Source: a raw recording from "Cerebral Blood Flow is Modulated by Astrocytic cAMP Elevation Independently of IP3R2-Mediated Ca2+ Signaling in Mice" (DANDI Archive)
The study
The authors ask whether a rise in cAMP in astrocytes, which wrap the brain's blood vessels, changes vessel diameter, and whether that needs calcium release through the IP3 receptor type 2. bPAC, a bacterial enzyme that makes cAMP under blue light, was expressed in mouse cortical astrocytes by AAV.

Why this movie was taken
It is one of many recordings, with control mice, IP3R2 knockouts, startle and whisker stimulation as comparisons; it was not chosen for what it shows and may be uneventful. An awake male bPAC mouse, 10 weeks, received a 1 s blue-light pulse at 14.2-15.2 s; the even flash then is light leaking into the camera. Somatosensory cortex is seen from above with a one-photon macroscope. Left: fluorescence of a red astrocyte calcium indicator (brighter when calcium rises; vessels dark; single cells not resolved). Right: smoothed change from the first 14 s (mid-grey none, white brighter, black dimmer; -26.9% to +26.9%). Blood volume, movement and bleaching also change brightness; motion and bleaching are not corrected. The clip is an excerpt, 0-89.4 s, 150 frames about 0.6 s apart, each averaging 3 raw frames. Scale not recorded; orientation may be rotated or mirrored.

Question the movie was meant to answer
Does the astrocyte calcium signal or the appearance of vessels change after the blue-light pulse and, if so, when, where and in which direction?

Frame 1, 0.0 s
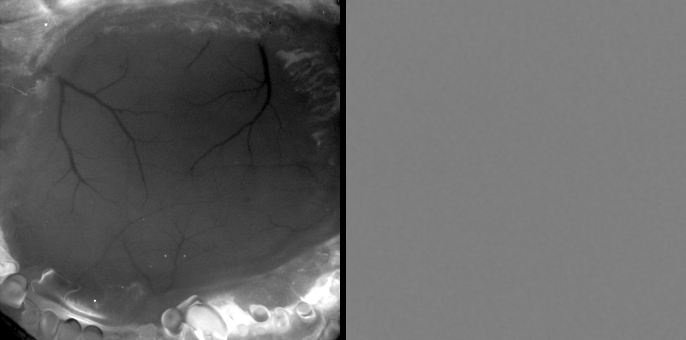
Astrocytes tile the cortex under this window and wrap its vessels with endfeet, so they sit between neurons and the blood supply. Here they carry a calcium indicator, and their pooled fluorescence forms the diffuse glow of the tissue. The branching pial vessels cross it as dark, tapering trees because blood contains no indicator and haemoglobin absorbs light; arteries and veins cannot be told apart with confidence from this view.

In other work, Gq-coupled receptors, for instance those engaged by noradrenaline during arousal, release astrocyte calcium from the endoplasmic reticulum through IP3R2. Astrocytes also make cAMP downstream of Gs-coupled receptors, and its effect on vessel tone is less settled. bPAC lets the experimenters raise cAMP directly in astrocytes, bypassing receptors. They can then ask whether calcium follows, and whether smooth muscle around the arterioles relaxes or contracts. A wider vessel would hold more blood and could itself dim the fluorescence, so a darker signal need not mean lower calcium.

For now bPAC has not been driven by the pulse, and the cortex is at baseline. The change map is almost uniformly neutral, with no local calcium rise and no vessel outlines, although this frame belongs to the reference period and one frame cannot show how stable that rest is.

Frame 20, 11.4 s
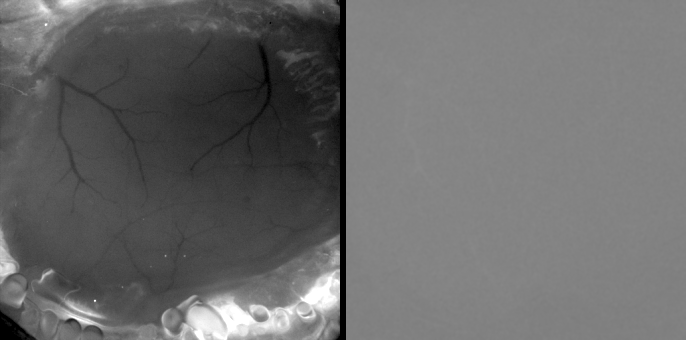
The astrocytes stay close to rest through most of this interval: the tissue glow wavers by less than 1% until about 10.8 s, with no patch of cortex showing a distinct calcium rise. At 11.4 s the exposed cortex is about 1% brighter while tissue beyond its margin is unchanged, and faint light traces follow several pial branches, most clearly the long branch on one flank. This precedes the pulse, so pulse-driven cAMP cannot explain it.

The brain has not moved, so displacement does not produce these traces. They run along whole vessels rather than one edge, and the contrast of several branches falls by 5-10%, about two to three times its usual frame-to-frame scatter. Slightly less blood or a small focus change would do this; vessel width does not change measurably. In awake mice arterial diameter fluctuates spontaneously as well as with locomotion (PMC7556878). The tissue brightening could be a small astrocyte calcium rise or less absorbing blood. A single frame cannot separate these, but later vessel-shaped changes must exceed this spontaneous background.

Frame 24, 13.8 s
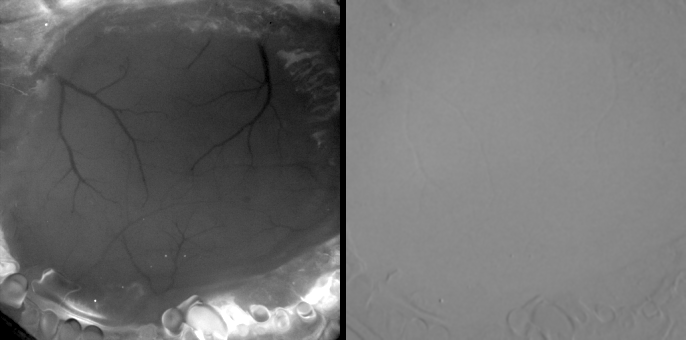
The mouse begins to shift slightly just before the pulse, while its astrocytes appear to be in a small spontaneous calcium rise. From 12.0 s cortex and window margin move together, by 0.1 pixel at first and about 0.3 pixel by 13.8 s, which explains the paired light and dark edges along the vessels and margin structures. The light traces of 11.4 s came before this movement, so it does not account for them; the vessels regain most of their contrast as it develops.

Over the same interval the cortical glow climbs to about 3% above reference at 13.2 s, then eases slightly by 13.8 s. It rises much more over the exposed cortex than at the margin, and similarly across most of the cortex. In other work, arousal and movement release noradrenaline, and astrocyte calcium follows arousal even in stationary mice (PMC10089924). That is a plausible cause here, though less absorbing blood could contribute, since vessels paled just as the glow began to rise. The rise precedes the pulse, so pulse-driven cAMP did not start it.

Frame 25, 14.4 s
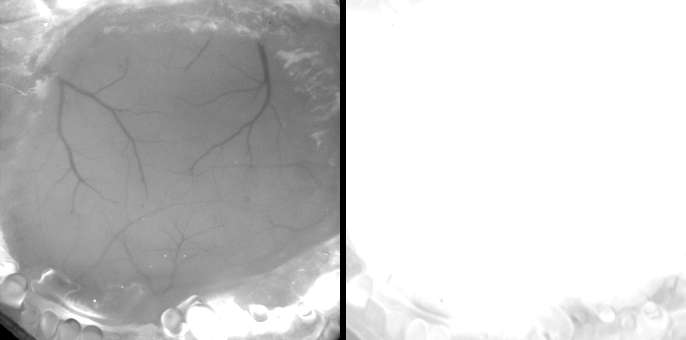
The blue pulse has begun, so bPAC in the astrocytes should now be converting ATP to cAMP. In neurons, bPAC-driven cAMP currents peak about 1 s after illumination starts and take about 10 s to halve (PMC8522238), so cAMP probably outlasts this 1 s pulse. Nothing here reports cAMP directly.

The mouse also moves as the light comes on. Between 13.8 and 14.4 s brain and window margin jump together by about half a pixel, opposite to the earlier drift. It may be startled by the flash or simply still moving, and either could add arousal-driven astrocyte calcium to whatever cAMP does.

The astrocytes' calcium cannot be read at this moment. The cortex brightens by about 40% between consecutive frames, almost evenly, and tissue beyond the margin by about 20%; that is largely leaked pulse light, which hides the rise under way at 13.8 s. Finer vessels stand out more, probably because haemoglobin absorbs blue light strongly, so this is not evidence that they dilated or filled.

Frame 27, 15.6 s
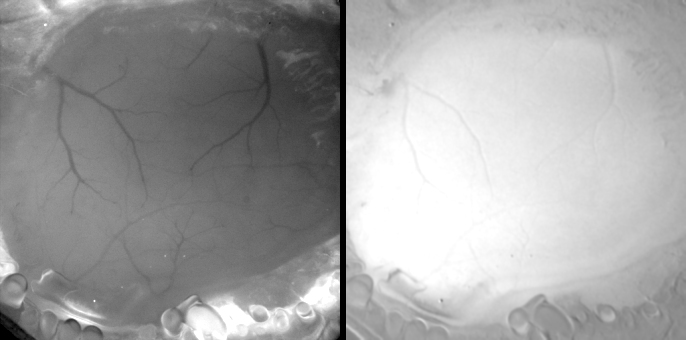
The astrocytes probably now have raised calcium across the exposed cortex. The pulse has ended and tissue beyond the margin is only about 6% above reference, yet the cortex averages 22% above it. The increase is greatest along one flank, around the lower branches of the two-armed vessel tree (27%, beyond the top of the change map), and smallest toward the opposite side (13%). Leaked light brightened the cortex almost evenly, so leftover leak fits this gradient poorly.

cAMP made by bPAC could be driving this rise, but the flash hid its onset. The pre-pulse increase was only about 3%, too small to supply most of it. The mouse moved further during the pulse, and the brain now settles about half a pixel from where it began, so startle or arousal may contribute. Some red calcium indicators also brighten directly under blue light (PMC13167472).

The vessels brighten less than the tissue, as expected of blood without indicator. Their trunks show no clear change in width, so dilation is not established.

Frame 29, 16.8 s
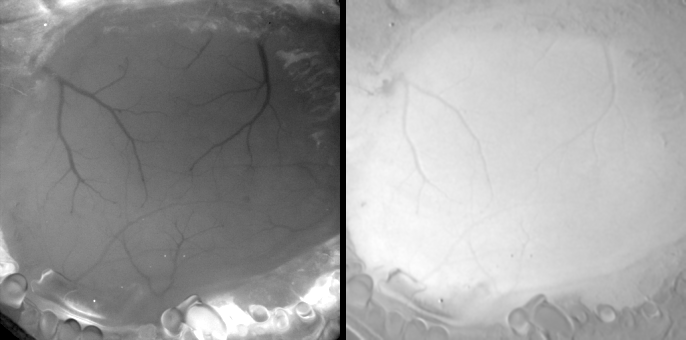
The astrocytes' calcium signal probably peaks around 16.2 s, about 1 s after the pulse ends, and is already falling by 16.8 s. From 15.6 to 16.2 s it grows by only about one percentage point, to 23%, in all regions together, rather than spreading from the flank. It then falls to 19%, roughly in proportion everywhere, so the flank remains about twice as elevated as the opposite side.

So small a late growth is weak evidence against direct blue-light activation of the indicator. Comparison helps more: another awake recording from this mouse, with no pre-pulse rise, grew from 24% to 33% after the light ended. A control mouse rose by about 10 points and peaked near 17 s, so the flash alone can probably raise astrocyte calcium through arousal. Under anaesthesia this same mouse brightened progressively during a 3 s pulse without moving, so arousal is unlikely to be the whole cause.

The signal falls as calcium is returned to stores and pumped out, perhaps helped by rising blood absorption. The vessel trunks keep their apparent width. Their outlines return on the flank mainly because the map is no longer saturated there, which is not evidence of dilation.

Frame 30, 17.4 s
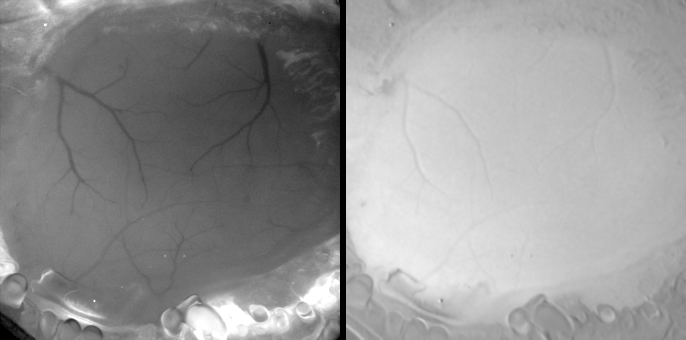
The astrocytes' pooled calcium signal keeps falling across the exposed cortex, but it remains about 16% above baseline and is still highest along the same flank. Tissue beyond the margin changes much less, so the decline belongs mainly to the cortex rather than to the lamp or camera. Calcium is probably being returned to stores and pumped out of the cells, while growing blood absorption could add to the dimming. cAMP may still be elevated at this point; if so, it is not holding calcium at its peak.

The dark traces of the flank branches weaken as the surrounding tissue dims, as expected if they mostly reflect blood lacking the indicator. One lower branch on the flank and the large trunk on the opposite side carry a light edge on one side only. Dilation should darken both borders, and the brain has stayed about half a pixel displaced since the pulse, which accounts for these edges. No trunk clearly widens, leaving a vascular response unproven.

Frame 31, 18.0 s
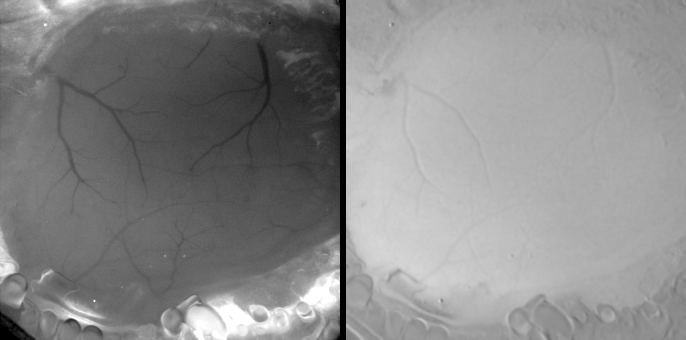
The astrocytes' pooled calcium signal keeps falling quickly across the whole exposed cortex, to about 11% above baseline. It is still about twice as high along the bright flank as on the opposite side. Because the decline is shared across the field, it fits calcium clearance in many astrocytes at once, but a growing blood volume could dim the cortex in the same broad way.

The vessels begin to differ. The two flank branches lose contrast along with the tissue, as blood lacking indicator should. Their light edges come from the unchanged half-pixel displacement of the brain. The broad oblique vessel below them behaves otherwise: it stays as dark relative to its surroundings as at 17.4 s, although the tissue has dimmed by nearly a third of its rise. Added blood or slight dilation there is therefore plausible, even though no vessel visibly widens in the fluorescence image.

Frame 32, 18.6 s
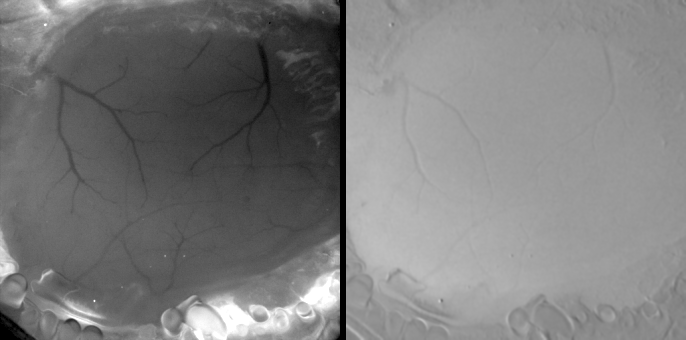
The astrocytes' pooled calcium signal is still falling across the whole exposed cortex and is now about 7% above baseline. It has fallen in the middle and on the opposite side proportionally faster than along the bright flank, which now holds more than twice their elevation. Astrocytes there may clear calcium more slowly, or a slower indicator or blood component may add to their signal. Continued calcium clearance explains the overall drop well, with rising blood absorption a possible contributor.

The vessels no longer follow the tissue. The oblique vessel keeps most of its extra darkness, the two flank branches stop fading, and the trunk on the opposite side is clearly darker than at rest. A simple lack of indicator should give weaker traces as the tissue dims, so slightly more blood in these vessels is now more plausible. The one-sided edges still reflect the displaced brain, and no lumen visibly widens.

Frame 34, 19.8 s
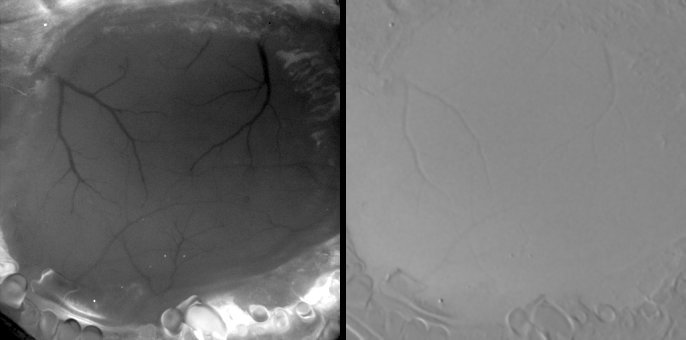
The astrocytes' pooled calcium signal has now lost most of its rise, about 3.5 s after its apparent peak. The cortex averages about 3% above baseline, with a remainder of 5% along the bright flank and about 1% on the opposite side. Calcium clearance remains the simplest explanation, although growing blood absorption could be speeding the apparent return.

The vessels are more informative now, because a simple lack of indicator should leave almost no trace once the tissue nears baseline. The oblique vessel nevertheless keeps over 40% more contrast than at rest, and the flank branches and opposite trunk stay about 10-20% above theirs. The displaced brain explains the paired edges but not this extra darkness along whole vessels. Slightly more blood in several pial vessels, by dilation or filling, is therefore likely, unless a small focus change sharpened them. Any widening is only a few percent, a small fraction of a pixel, so its size cannot be established.

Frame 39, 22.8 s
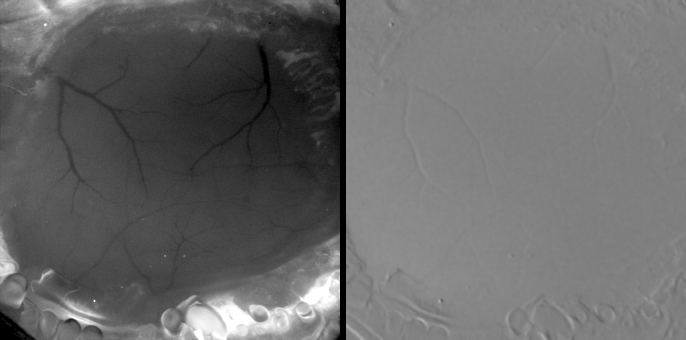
The astrocytes' pooled calcium signal settles close to its pre-pulse level. Most of the remaining drop occurs by about 21.0 s; the fall then slows almost to a halt, leaving 2-3% elevation along the bright flank. This slowing fits calcium clearance approaching rest, since pumps remove less as calcium falls. If cAMP is still raised, it is not sustaining a broad calcium increase, although absorption by extra blood could hide a small one.

The oblique vessel's extra darkness fades more slowly than the tissue signal. It is about a third above its resting contrast at 21.0 s, when the tissue is within 1% of baseline, and about a fifth above at 22.8 s. A brief increase in blood there, trailing the calcium signal by several seconds, fits this well. The flank branches have almost regained their resting contrast. Their paired edges come from the brain remaining half a pixel displaced and are not evidence of narrowing. No lumen changes width enough to see.

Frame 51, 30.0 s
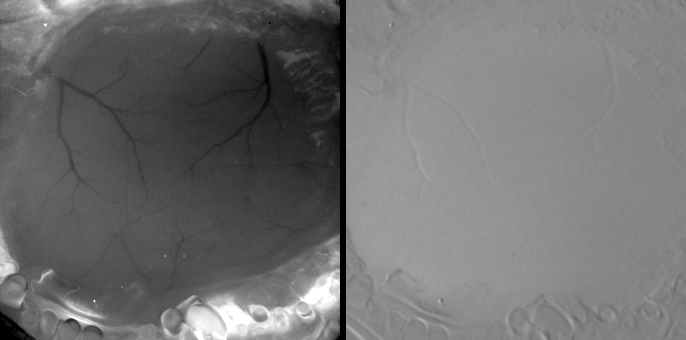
The astrocytes' pooled calcium signal stays close to its pre-pulse level but is not flat. Two slight brightenings of about 2% come at 25.2-25.8 and 28.2 s, and at 30.0 s the cortex steps up to about 3%. The step is nearly as large across the middle as along the bright flank, which only looks brighter because it never quite returned to rest. These may be small spontaneous calcium fluctuations or changes in blood absorption. If bPAC's cAMP is still elevated, it is producing no sustained, large calcium change at this scale.

The vessels show no developing dilation. The oblique vessel is back near its resting contrast by 27.6 s, so its extra blood was temporary. The flank branches stay within a few percent of theirs, and their light edges persist because the brain remains displaced by the same half pixel; they do not indicate narrowing. No lumen visibly changes width.

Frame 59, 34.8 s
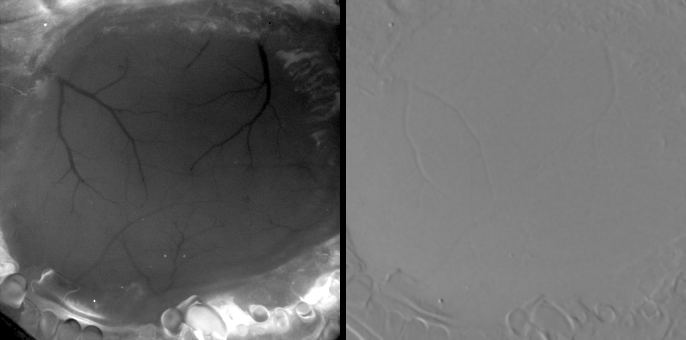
The astrocytes probably pass through a second, much smaller calcium fluctuation. The cortex keeps brightening after 30.0 s, peaks about 5% above its pre-pulse level at 32.4 s, then falls from 33.0 s and is back by 34.8 s. The brightening at 30.0 s was therefore the start of a rise lasting about 5 s, less than a quarter of the post-pulse peak but larger than the 3% rise before the pulse. It lifts most of the cortex by similar amounts and the least bright side less. Coming some 15 s after the pulse, it fits spontaneous arousal as well as lingering cAMP. A brief fall in blood absorption could also brighten the tissue.

The lower flank branch loses about 6% of its contrast at the peak and regains most of it as the glow falls, while the oblique vessel turns darker again by 34.8 s. Blood leaving and refilling these vessels could help brighten and then dim the cortex, though a small focus change could too. The paired edges are the constant brain displacement, and no lumen visibly changes width.

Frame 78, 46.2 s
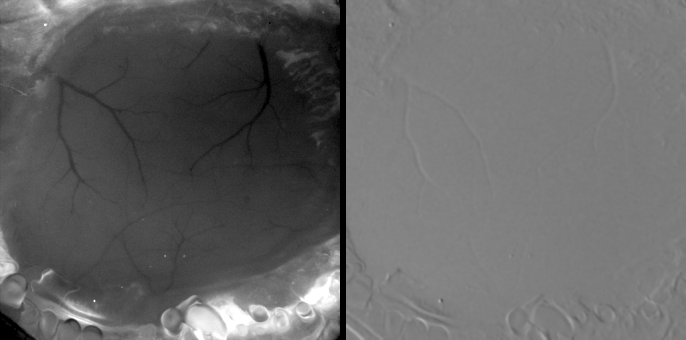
The astrocytes' pooled calcium signal remains near its pre-pulse level for these 11 s. The cortex sits about 1-1.5% low from 35.4 to 42.6 s, brightens to about 1% above reference around 44 s, and settles again by 46.2 s. A sustained calcium response to any lingering cAMP is still not seen.

The pial vessels may carry slightly less blood than at rest. The lower flank branch has a few percent less contrast than before the pulse, most when the tissue brightens at 44.4 s, and the opposite trunk turns light from about 37 s. The brain has not moved since the pulse, so displacement cannot explain a change that develops now, although it still produces the paired edges on the second flank branch. That branch keeps its resting contrast, so the change is not shared by all vessels. Slight narrowing through contracting smooth muscle is possible, as is a small focus change; no lumen measurably narrows. So long after the pulse, spontaneous vessel tone could also explain this.

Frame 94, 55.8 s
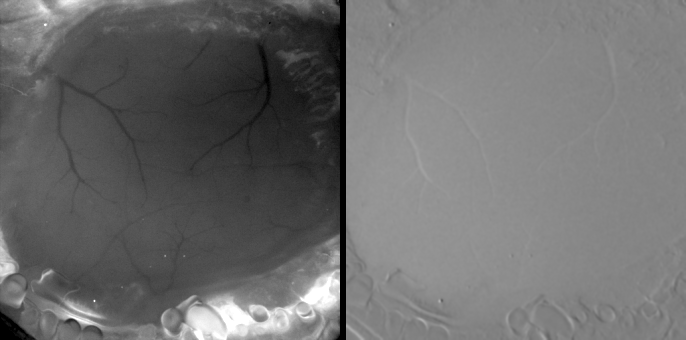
The astrocytes' pooled calcium signal stays near its pre-pulse level until 54.0 s, apart from a faint flicker at 48.0 s and a dip of about 1% near 51 s. By 55.8 s the exposed cortex is nearly 3% brighter, broadly and only somewhat more toward the flank that responded most after the pulse. More than 40 s after the pulse, this fits spontaneous arousal at least as well as lingering cAMP, and its duration cannot yet be judged.

The pial vessels lighten at the same moment. Both flank branches and the opposite trunk's long oblique branch lose roughly 7-12% of their contrast along their whole length, and fine side twigs follow. The brain has not moved, so this is not displacement. Less blood in these vessels, perhaps from brief narrowing, is a good explanation and would also help brighten the tissue. A slight focus change could contribute, although defocus should broaden the vessels and they do not broaden. No measurable constriction is established.

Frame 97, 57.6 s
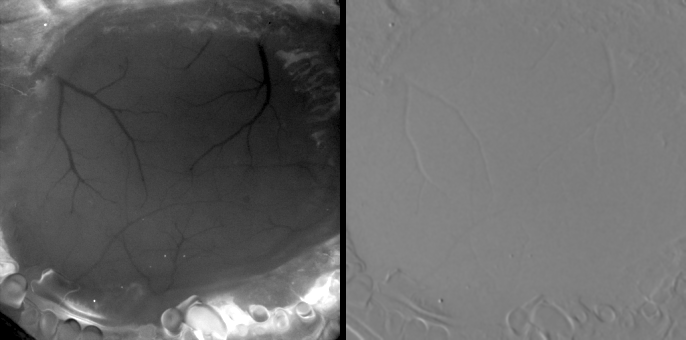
The small brightening at 55.8 s ends quickly: the cortical glow peaks about 3% above reference at 56.4 s, then falls to about its pre-pulse level by 57.6 s. Astrocyte calcium could have risen and cleared, but the vessels change at the same time, so blood or focus probably contributes.

The pial vessels lose much of their lightening. The two flank branches and the opposite trunk's oblique branch regain most of their contrast, and fine lower twigs turn faintly dark. The broad oblique vessel again shows a dark trace and stands out more, as it did when the cortex dimmed at 34.8 s. Blood refilling slightly relaxed vessels would darken vessels and tissue together; a small focus shift could also sharpen the vessels. Any narrowing at 55.8 s was therefore at most brief, and a spontaneous fluctuation fits better than a lasting cAMP effect. No lumen measurably widens.

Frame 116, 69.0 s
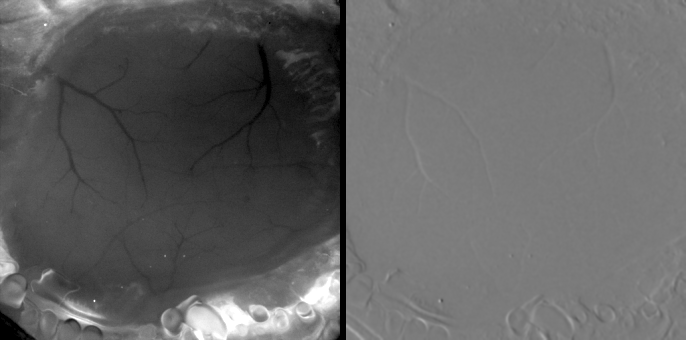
The astrocytes' pooled calcium signal shows no new sustained rise. The cortical glow wavers between reference and about 2% below it, touching reference near 61 and 63.6 s and dipping at 62.4 and 65.4 s, then holds about 1% low to 69.0 s. Slightly lower resting calcium could explain this, but the step is small and uncorrected bleaching would lower the glow too.

The pial vessels swing back toward lightening. The flank branches and the opposite trunk's oblique branch lose contrast around 61 to 63 s, regain part of it by 65.4 s and lose it again by 69.0 s, when the lower flank branch is about 12% below rest. The broad oblique vessel now pales with them. Because the vessels are light while the tissue is still dim, vessel blood and tissue brightness do not move exactly in step. Fluctuating tone or filling of the vessels is possible, and small focus changes remain an alternative, but the brain's position is steady, so displacement is not. No lumen measurably narrows, and this back-and-forth fits spontaneous variation better than a steady cAMP effect.

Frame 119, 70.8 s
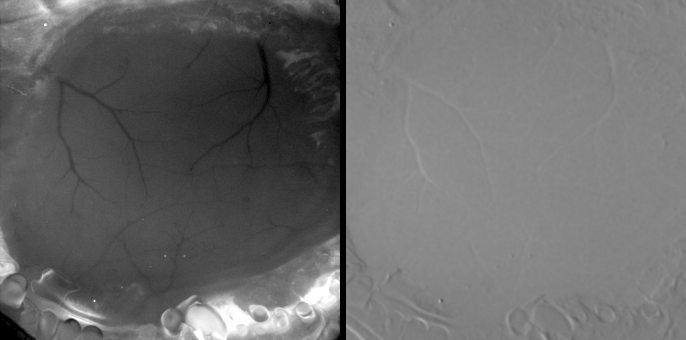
The astrocytes may begin another small calcium rise. The cortical glow climbs from about 1% below reference at 69.0 s to nearly 2% above it at 70.8 s, by similar amounts along the flank, in the middle and on the opposite side. Unlike the post-pulse rise, this one has no clear regional gradient. Its recurrence more than 50 s after the pulse fits spontaneous, arousal-like activity better than a delayed cAMP effect. The recovery also means bleaching, which does not reverse, cannot alone explain the dimmer level at 69.0 s.

The pial vessels lighten further and over a wider network. Both flank branches, their shared stem and the branches of the opposite trunk are now paler than at rest, the lower flank branch by about 16%. They had begun to pale at 69.0 s, before the tissue brightened. Less blood in pial and perhaps unresolved vessels could therefore supply part of the broad brightening, alongside or instead of calcium. The brain has not moved, no lumen measurably changes width, and a focus change remains possible.

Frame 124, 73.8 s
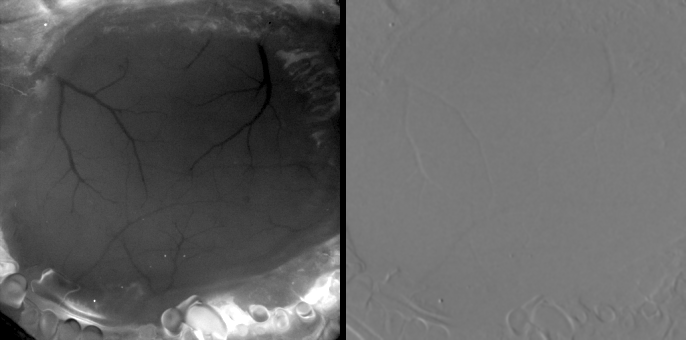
The small rise in the astrocytes' pooled calcium signal ends within a few seconds. The cortical glow stays nearly 2% above reference through 72.6 s, then falls at 73.2 and 73.8 s to about 1% below it. Calcium clearance could explain the fall, but the vessels again change with it, so added blood absorption may contribute.

The mouse also shifts slightly: between 70.8 and 71.4 s cortex and margin move together by about a tenth of a pixel, back toward their original position, and stay there. This alters the paired edges on the flank branches and opposite trunk. It does not explain the later recovery of contrast by 73.8 s along both flank branches and the trunk's oblique branch, or the oblique vessel turning about a third darker than at rest, as it did when the cortex dimmed at 34.8 and 57.6 s. This repetition makes spontaneous changes in blood volume more plausible. A small focus change could still sharpen the vessels, no lumen measurably widens, and nothing ties these swings to cAMP.

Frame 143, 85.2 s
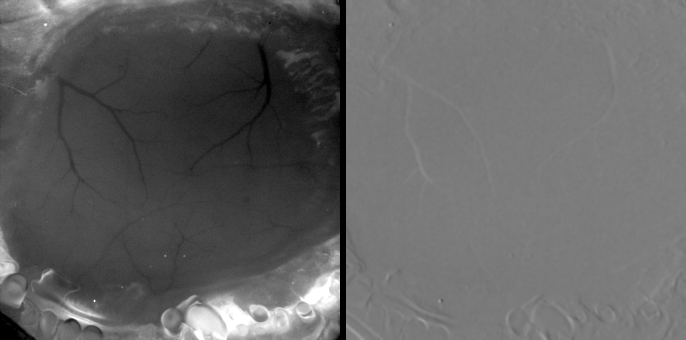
The cortex dims below its pre-pulse level and stays there for most of this interval. The glow keeps falling to about 3.5% below reference at 75.6-76.2 s, lifts to about 1.6% below near 78 s, sits near 3% below through 84 s, and returns to about 1% below by 85.2 s. Lower astrocyte calcium or more blood could cause the dip; slow bleaching probably supplies part of it, since tissue beyond the margin is also about 1.5% low, but the recovery argues against bleaching alone.

The pial vessels swing again toward lightening. Both flank branches and the opposite trunk's oblique branch lose 13-20% of their contrast near 77 s, regain part of it while the tissue is dim, and lighten again by 85.2 s. The broad oblique vessel is darkest relative to rest around 75.6 s and nearly loses its trace by the end. Changes in vessel tone and blood volume fit this repeated pairing; small focus shifts could contribute, but the brain's position is steady. No lumen measurably narrows, and the reversals about 60 to 70 s after the pulse give no sign of a lasting cAMP effect.

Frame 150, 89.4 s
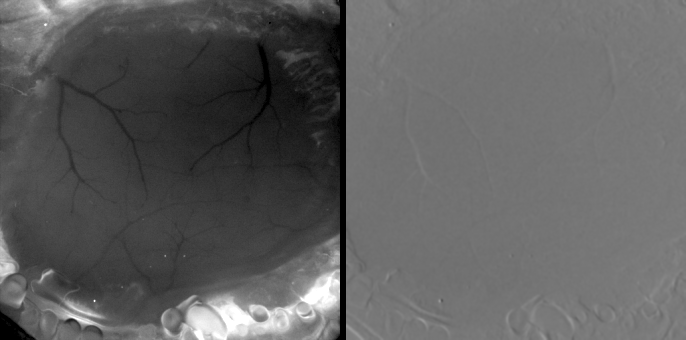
The astrocytes' pooled calcium signal flickers around a level slightly below rest. The cortex dims at 86.4 s, recovers to about 1% below reference by 87.6 s and ends about 2.5% below it at 89.4 s, a change too small and reversible to count as a late calcium response.

The pial vessels flicker with it: the light traces on both flank branches and the opposite trunk weaken, return and weaken again. At 89.4 s the trunk's oblique branch has nearly lost its trace, and fine vessels look clearer in the fluorescence. The brain's position is steady, so movement in the image plane is not the cause. Reversals within about a second are quick for arteriolar smooth muscle, so passive changes in venous filling or small focus changes may be likelier than active tone.

Overall, the calcium signal probably rose briefly after the pulse, peaking near 16.2 s at about 23% and largely clearing by 21 s. The rise already under way before the pulse was only about 3%, but the mouse also moved during the flash, so cAMP's share is not isolated. Vessel blood probably increased for some seconds afterwards, while no lasting dilation or constriction is established.

